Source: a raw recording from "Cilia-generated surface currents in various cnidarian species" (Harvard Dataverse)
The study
Live cnidarians of many groups (corals, anemones, octocorals, hydrozoans, jellyfish and others) were filmed after a concentrated suspension of fluorescent beads was applied, to trace any water movement along the body surface. There are usually three specimens or colonies per species, with no recorded treatments or controls.

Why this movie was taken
It is one of three colonies filmed for Menella, a gorgonian octocoral whose branches bear retractile eight-tentacled polyps. Beads of 63-75 µm were applied at an unrecorded time. This is magnified colour-camera video under red fluorescence lighting. Beads are bright dots, clumps or clouds, and discs when out of focus; glow enlarges them. Cilia are not labelled and no tissue stain is recorded. The round black border is the edge of the optics. The excerpt is a fixed window, 20.0 to 69.9 s of a 138 s video: 300 frames, 0.1668 s apart (one in five kept), margins cropped. The file was truncated and its frame rate inferred from sibling videos. Scale and orientation are unknown. Beads can also move by sinking, leftover flow or the animal's movements, or stick in mucus; whole-view shifts and focus or brightness changes can come from the camera or operator.

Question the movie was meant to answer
Do beads on or near the colony surface move, and if so where, in which direction, and in a way that suggests surface currents or some other cause?

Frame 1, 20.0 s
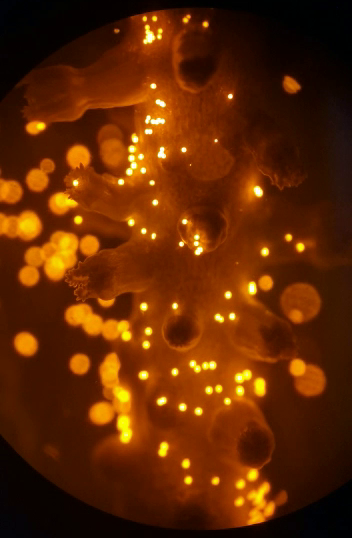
This is a gorgonian branch, a colony of small polyps joined by a shared tissue, the coenenchyme, which is stiffened by calcareous sclerites and threaded with canals that link the polyps' gut cavities. In octocorals generally, each polyp spreads eight pinnate tentacles to catch particles, and flagella in a pharyngeal groove, the siphonoglyph, drive water into the gut. Many cnidarians also have ciliated, mucus-covered surfaces that can carry particles along; whether Menella's outer surface does so is what the beads test. At 63-75 µm they are heavy enough to sink, so sustained, directed travel along tissue would be more telling than drift.

The polyps are now partly extended but not feeding with open crowns. Several stand out from the branch as stout columns ending in short, bunched, frilly tentacles, while others face us as pale-rimmed mounds with dark centres, probably folded crowns or mouth regions. Handling or the bead load may have caused this, or it may be their resting posture. Many sharp beads lie on the coenenchyme between polyps, a few sit on one mound's rim, perhaps held by mucus, and a single bead sits among the bunched tentacles of the middle side-facing polyp. The large soft discs are beads outside the focal plane. One frame cannot show motion, so any current remains undetermined.

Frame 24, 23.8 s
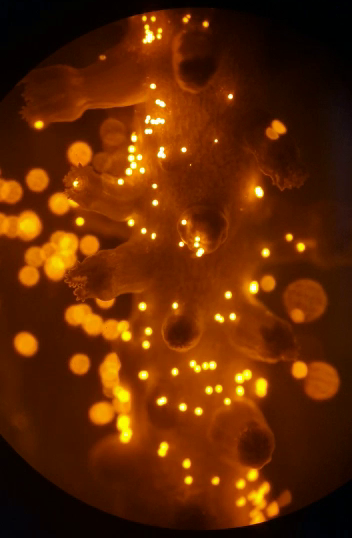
The colony holds its polyps half-extended, with no visible contraction or crown opening, while suspended beads drift past an almost still layer of beads on the coenenchyme. Most surface beads keep their spacing, so they are probably resting on the tissue or held by mucus, and any ciliary transport there is too weak to shift them in about four seconds.

One bead is a possible exception: on the coenenchyme between the side-facing polyps and the bead-bearing mound, it creeps steadily toward a stationary neighbour by roughly half its apparent diameter. Local ciliary transport, sliding mucus or slow rolling could each explain it.

The faster beads are off the surface. A soft-focus pair travels obliquely toward the frilled polyp on one flank, another bead leaves the tip of the uppermost side-facing polyp, and a defocused disc crosses the branch while fading. These differing directions suggest water moving differently at several depths, probably leftover flow plus sinking, rather than one coordinated surface current.

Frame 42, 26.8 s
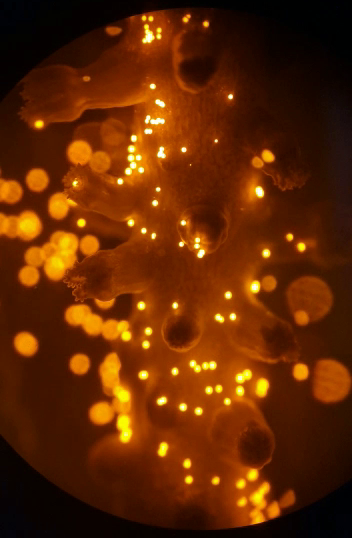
The colony stays half-extended, with no crown opening or contraction, while water keeps moving past it and most beads on the coenenchyme hold their spacing. The soft-focus pair glides steadily alongside the frilled flank polyp and over its base, without stopping or turning toward its tentacles, so capture or a strong feeding current there looks unlikely. A small bead crosses the uppermost side-facing polyp's column in roughly the same direction, which suggests shared bulk drift or sinking.

Near the opposite-flank polyp farther along the branch, two large out-of-focus discs and the smaller beads beside them move outward while the polyp stays still. The large discs move faster than the sharper beads close to tissue, as expected for flow slowed near a surface, though depth and direction of gravity are unknown.

The creeping coenenchyme bead continues at about its earlier pace, but now veers aside toward the branch midline, short of its neighbour, and looks smaller. Rolling, mucus slip, weak ciliary transport or near-surface drift all fit; the lack of matching motion in its neighbours argues against a broad surface current.

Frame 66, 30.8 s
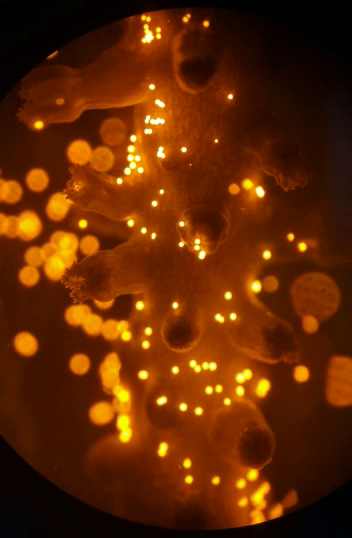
The middle side-facing polyp closes its crown over a bead. That bead had sat almost still among its bunched tentacles; between about 28.3 and 28.9 s the tentacles on one side fold in, the crown's edge draws back, and most of the bead's bright face vanishes within two or three frames, leaving only a faint glow. Such a fast fold points to muscle, and wrapping a held particle is how polyps bring food to the mouth. Whether the bead was swallowed or merely covered cannot be seen.

Drifting beads, by contrast, pass the polyps without being collected. The soft-focus pair has cleared the frilled flank polyp and now moves obliquely over the branch beside a stationary bead, its two beads slowly separating. The bead over the uppermost side-facing polyp travels toward the tentacles at a similar angle, while one beyond that polyp goes faster. Similar headings at unequal speeds fit bulk drift sheared with depth better than a current driven by one polyp. Past the opposite-flank polyp, the large discs still move outward.

Most coenenchyme beads keep their places. The creeping bead advances toward the midline by another half diameter, and beads on the mound rim shift barely. Slipping in mucus, rolling or weak ciliary beating could explain this; organised surface transport is not evident.

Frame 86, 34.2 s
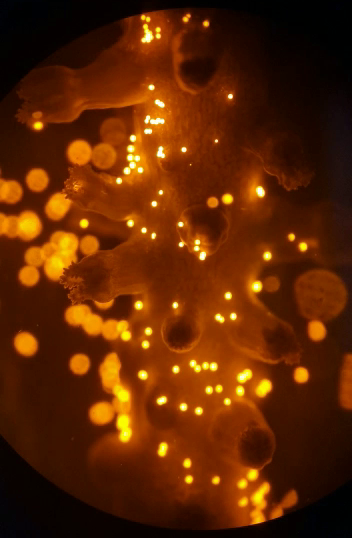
The polyps may be starting to extend a little further. Tentacle tips on both flanks reach slightly outward, most visibly on the frilled flank polyp, by more than the nearby surface beads shift. Opposite directions on the two sides argue against a simple view shift, but the change is small and no crown opens. If real, it could be slow relaxation of retractor muscles or rising hydrostatic pressure in the gut cavities.

Water still carries beads past without capture. The soft-focus pair crosses the branch toward the bead-bearing mound at a steady pace. The bead over the uppermost side-facing polyp reaches its tentacle bases on a similar heading, beside a bead that stays almost put. Such matching paths far apart support bulk drift or sinking over local pumping. On the opposite flank, the large discs keep drifting outward, so flow still differs with position or depth.

The creeping coenenchyme bead barely advances, and its neighbours hold their places. Intermittent slipping or rolling now looks likelier than continuous ciliary transport.

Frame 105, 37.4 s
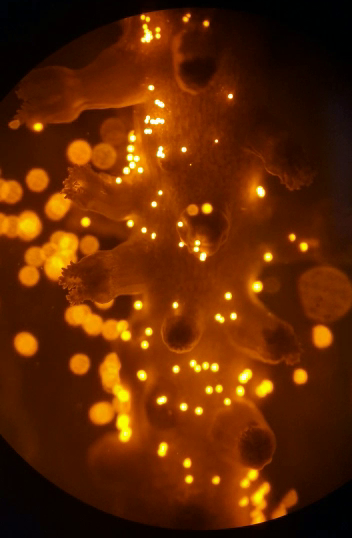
The polyps remain half-extended, and suspended beads slip past them without being caught. The bead that reached the uppermost side-facing polyp's tentacle bases carries on beyond the tentacle tips, with no visible tentacle response, while its neighbour stays almost in place. It was therefore probably passing at another depth rather than being drawn toward the mouth. The soft-focus pair likewise moves onto the near edge of the bead-bearing mound without stopping, and the mound's own rim beads hardly move. These similar headings still favour bulk drift over local pumping.

By the opposite-flank polyp, the large disc continues outward, the smaller one moves obliquely, and a third widens and fades beside an almost fixed bead, as it drifts farther from the focal plane; whether it sinks or rises is unclear.

Tentacle tips still edge outward, and some flank beads shift outward by similar small amounts. The discs resting behind the colony do not move at all, so neither a view shift nor a magnification change can explain this. The polyps are probably lengthening slowly, or the branch swelling, and the moving tissue carries the beads lying on it. The creeping coenenchyme bead hardly advances, so sustained surface transport remains unsupported there.

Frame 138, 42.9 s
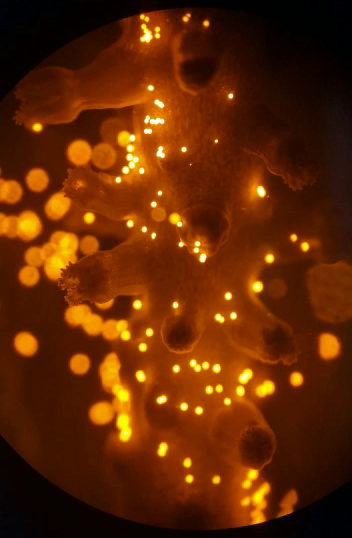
Water around the colony is moving in several directions at once, while the polyps stay half-extended and take up none of the drifting beads. The soft-focus pair skirts the bead-bearing mound and moves off its far side toward the flank polyps; neither bead turns into the dark centre, so feeding intake there remains unsupported. Between two of those flank polyps, another bead moves inward, against the pair's heading. Past the opposite-flank polyp, the large discs keep drifting outward while the smaller bead nearest its tentacles moves slightly toward the branch. Opposing paths fit eddying leftover flow or depth shear better than sinking alone. The bead enclosed by the middle side-facing polyp has not reappeared.

The opposite-flank polyp's tentacle tips swing slightly sideways toward the branch, but reach no less far, while nearby beads edge outward. This is unlike a whole-view shift and suggests slight muscular flexing on top of slow extension.

On the coenenchyme, one bead at the end of a short chain creeps away from still neighbours. Slipping or rolling in mucus seems likelier than a broad ciliary current.

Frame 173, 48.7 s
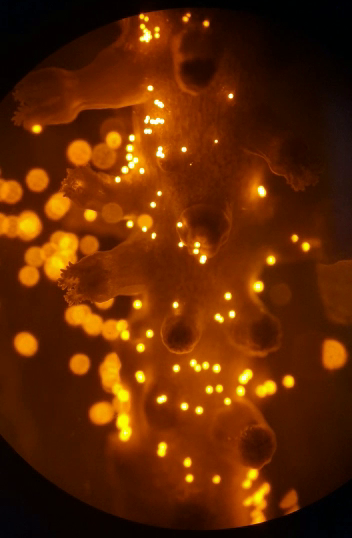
One polyp on the opposite flank, beside the drifting large discs, has abruptly contracted. Its column kept its outward-pointing shape until about 47.5 s; the frilly tentacle tips were drawn out of view by about 47.9 s, and within roughly a second the column shortened into a rounded mound. Muscle best explains this speed: octocoral retractors run along the mesenteries and can pull the crown inward while gut fluid is displaced. A bead near the polyp's base shifts slightly toward the branch at the same time, probably because contracting tissue tugged it. The event supports my earlier reading of slight muscular flexing here.

The trigger is unclear. No bead visibly strikes the polyp, although one drifts about a bead's diameter from its tips; mechanical irritation or spontaneous activity are possible. Neighbouring polyps hold their posture, so no colony-wide response is visible yet.

The soft-focus pair continues toward the other flank, separating and blurring further, while most coenenchyme beads stay put. Water was already moving before this contraction, which therefore cannot explain the earlier drift.

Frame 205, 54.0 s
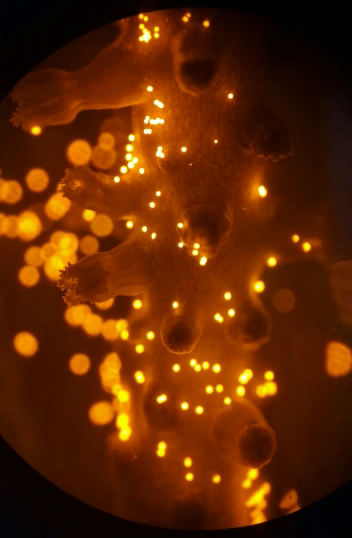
A second polyp on the same flank now contracts. It keeps its frilly tentacles outstretched until about 50.5 s, then by 51.4 s has drawn crown and column back into a dark, scalloped mound. That speed again points to retractor muscle. The first contracted polyp keeps sinking toward the branch, quickly at first and then more slowly, perhaps as fluid leaves its gut cavity into the canals. Two withdrawals about three seconds apart could reflect nerve-net conduction, known in other octocorals, or independent irritation. The bead-bearing mound between them along the branch shows no response, and the side-facing polyps on the other flank stay extended, so any spread is patchy.

Just beyond the first mound, a bead travels inward until it nearly meets a cluster, while the large disc beside it still moves outward. The bead was already drifting slowly inward before the first withdrawal; about a second after that began, it starts to speed up, reaching roughly three times its earlier pace. Water drawn in behind the withdrawing polyp may have helped, but the bead keeps speeding up after the polyp slows and the disc does not change pace, so entry into a faster layer of eddying water is as likely. The remaining soft-focus bead passes uncaptured between the extended polyps, and most coenenchyme beads stay put.

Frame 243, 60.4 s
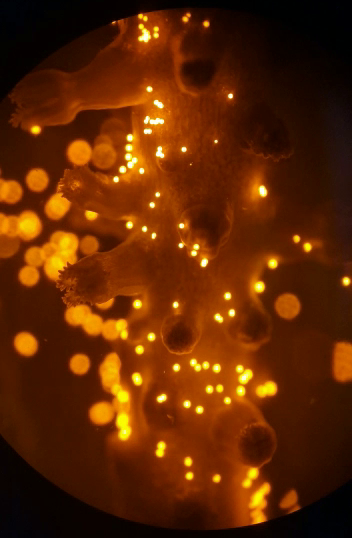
The two contracted polyps stay withdrawn as mounds, with no re-expansion, and no third polyp joins them. The polyps on the other flank remain extended, so whatever triggered the contractions has not visibly spread.

Water still moves around the quiet tissue. The inward-travelling bead does not stop at the cluster as my last note suggested. It passes the cluster at a nearly constant speed and emerges nearer the branch without displacing those beads, so it is probably at a different depth. A second sharp bead enters beyond the flank and also heads inward, while the large defocused disc there drifts outward. With no polyp moving, muscular tugging cannot drive this. Depth-layered recirculation fits best, though weak ciliary entrainment near tissue remains possible.

Between the extended polyps, the remaining soft-focus bead slides outward past their crowns, uncaptured, among stationary discs. Most coenenchyme beads hold still; one creeps toward its neighbour, again suggesting local slipping or rolling.

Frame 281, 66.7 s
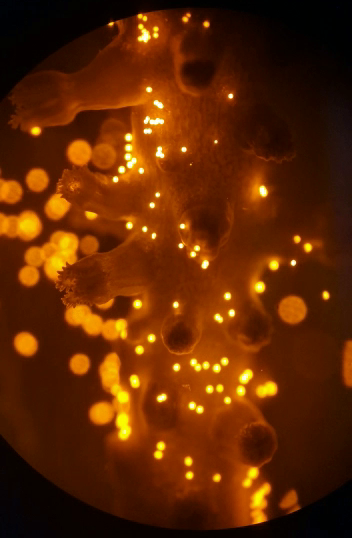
The flow beside the contracted polyps is now better resolved as a layered circulation, and the polyps show no muscular event that could drive it. The two withdrawn polyps stay as mounds, about 19 and 16 s after they began contracting. Their rims shift only slightly and no crown re-emerges, so either re-inflation is slow or the retractors remain active.

Beyond this flank, the sharp bead keeps moving inward at a steady pace and sharpens, while a second bead follows on a similar heading and speeds up. The large disc still moves outward and swells as it leaves focus. Inward and outward travel at different depths fits recirculating water, perhaps leftover stirring or lamp-driven convection; sinking alone does not.

The older inward bead slows to roughly half its speed over the coenenchyme, as expected in slower water near tissue or with mucus drag. Sustained ciliary propulsion would not predict this. The creeping bead, moving in nearly the opposite direction, also slows as it nears its neighbour, while most other surface beads stay put. Organised surface transport remains unsupported.

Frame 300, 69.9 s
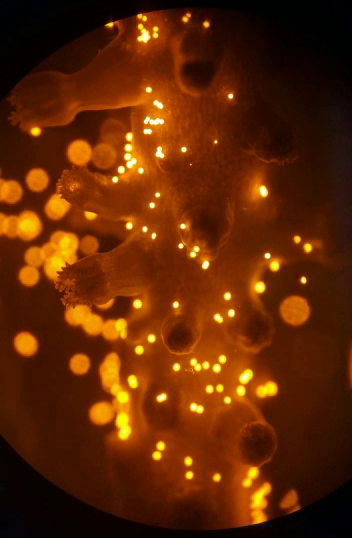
Water still flows inward over this flank while the colony stays quiet, and the two contracted polyps remain mounds about 22 and 19 s after withdrawing, so recovery is slow. The leading sharp bead passes a stationary bead beside the nearer mound at nearly constant speed, without displacing it. The follower takes a more oblique path and sharpens, while the large disc still creeps outward and blurs further.

A faint speck crosses the coenenchyme at a similar speed to the sharp beads and parallel to the follower, and a curled filament, probably debris or mucus, also drifts between still beads. This overlying water is therefore moving, while beads touching tissue are held by weight, friction or mucus. The older inward bead advances only about an eighth as far as the leading sharp bead, so it has probably all but settled on the tissue, and the creeping bead nearly closes on its neighbour.

Over this excerpt, depth-layered water flow explains most of the motion of suspended beads. On the flanks, slowly lengthening polyps and swelling tissue carry resting beads outward, and fast contraction adds local tugging and perhaps brief water displacement. Weak ciliary transport cannot be excluded, but no organised surface current is evident.

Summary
This gorgonian branch is a colony whose polyps are known from octocoral anatomy to share canals through the coenenchyme, with muscles retracting the crowns and gut fluid re-extending them. From 20.0 s the polyps stood partly extended and never opened a feeding crown. No drifting bead was caught, but at about 28.3-28.9 s one side-facing polyp folded its tentacles over a bead already lying in its crown; the bead did not reappear, and whether it was swallowed or only covered is unknown. Water kept carrying suspended beads past in differing directions, while most beads on tissue held their places or crept slowly. One soft-focus bead pair passed a frilled polyp (by 26.8 s), crossed the branch (30.8 s) and skirted a mound (42.9 s) without capture.

Between about 47.5 and 48.7 s, one polyp withdrew into a mound. A second on the same flank followed between about 50.5 and 51.4 s. The speed points to retractor muscle, though the trigger is unknown. Neither had re-extended by 69.9 s, and the other flank's polyps stayed out. Bead drift began before these contractions and continued long after, so muscle did not start it, although one nearby bead sped up about threefold in the seconds after the first withdrawal.

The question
The movie answers partly. Beads clearly move near the colony. Off the tissue, the soft-focus pair crosses the branch (20.0-42.9 s), large discs move outward from the contracting flank (20.0-54.0 s), and sharper beads travel inward there (54.0-69.9 s). Opposing directions and differing speeds suggest depth-layered water movement, whose source is unknown. In the two sibling colonies too, most tracked beads barely moved while a few drifted in differing directions.

On the tissue, midline beads stay nearly fixed, while several flank beads creep outward on both sides, by up to about two apparent diameters. Beside many of them the tissue itself moves outward, by up to about one bead diameter, so lengthening polyps or swelling tissue explain much of this creep. A few beads outrun the tissue, which leaves slipping, rolling, mucus or weak cilia. Ciliary surface flows are known in stony and black corals (PMC13319206); here one is neither shown nor excluded.

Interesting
1. Two polyps on one flank withdrew about three seconds apart, while a mound between them and the opposite flank did not respond. This could be limited nerve-net conduction or two independent reactions. I am confident of the events but not of any link. Touching one polyp repeatedly, with and without magnesium anaesthesia, and timing its neighbours would test this.

2. The extended polyps' crowns advanced slowly outward between 20.0 and 69.9 s, by roughly one apparent bead diameter, past resting background discs that did not move. That excludes a view shift or magnification change and favours real elongation or branch swelling, perhaps from gut fluid. The advance began before the contractions, so displaced fluid cannot explain all of it. I am confident of the movement, less so of its cause. Bead-free filming with tissue landmarks, plus dye tracing in the canals, would test it.

3. One crown folded over a bead within about half a second, yet beads drifting past other crowns drew no response. Contact may be needed to trigger folding, or the fold may have been spontaneous. I am confident of the fold, not of ingestion. Placing single beads on crowns and looking later for beads in the gut would test it.

4. Withdrawal took about a second, but no crown returned within roughly 19-22 s. This could reflect fast muscle paired with slow re-inflation, or sustained retraction. The asymmetry is clear, its cause uncertain. Longer recordings, with gut pressure or muscle activity measured, would separate these.

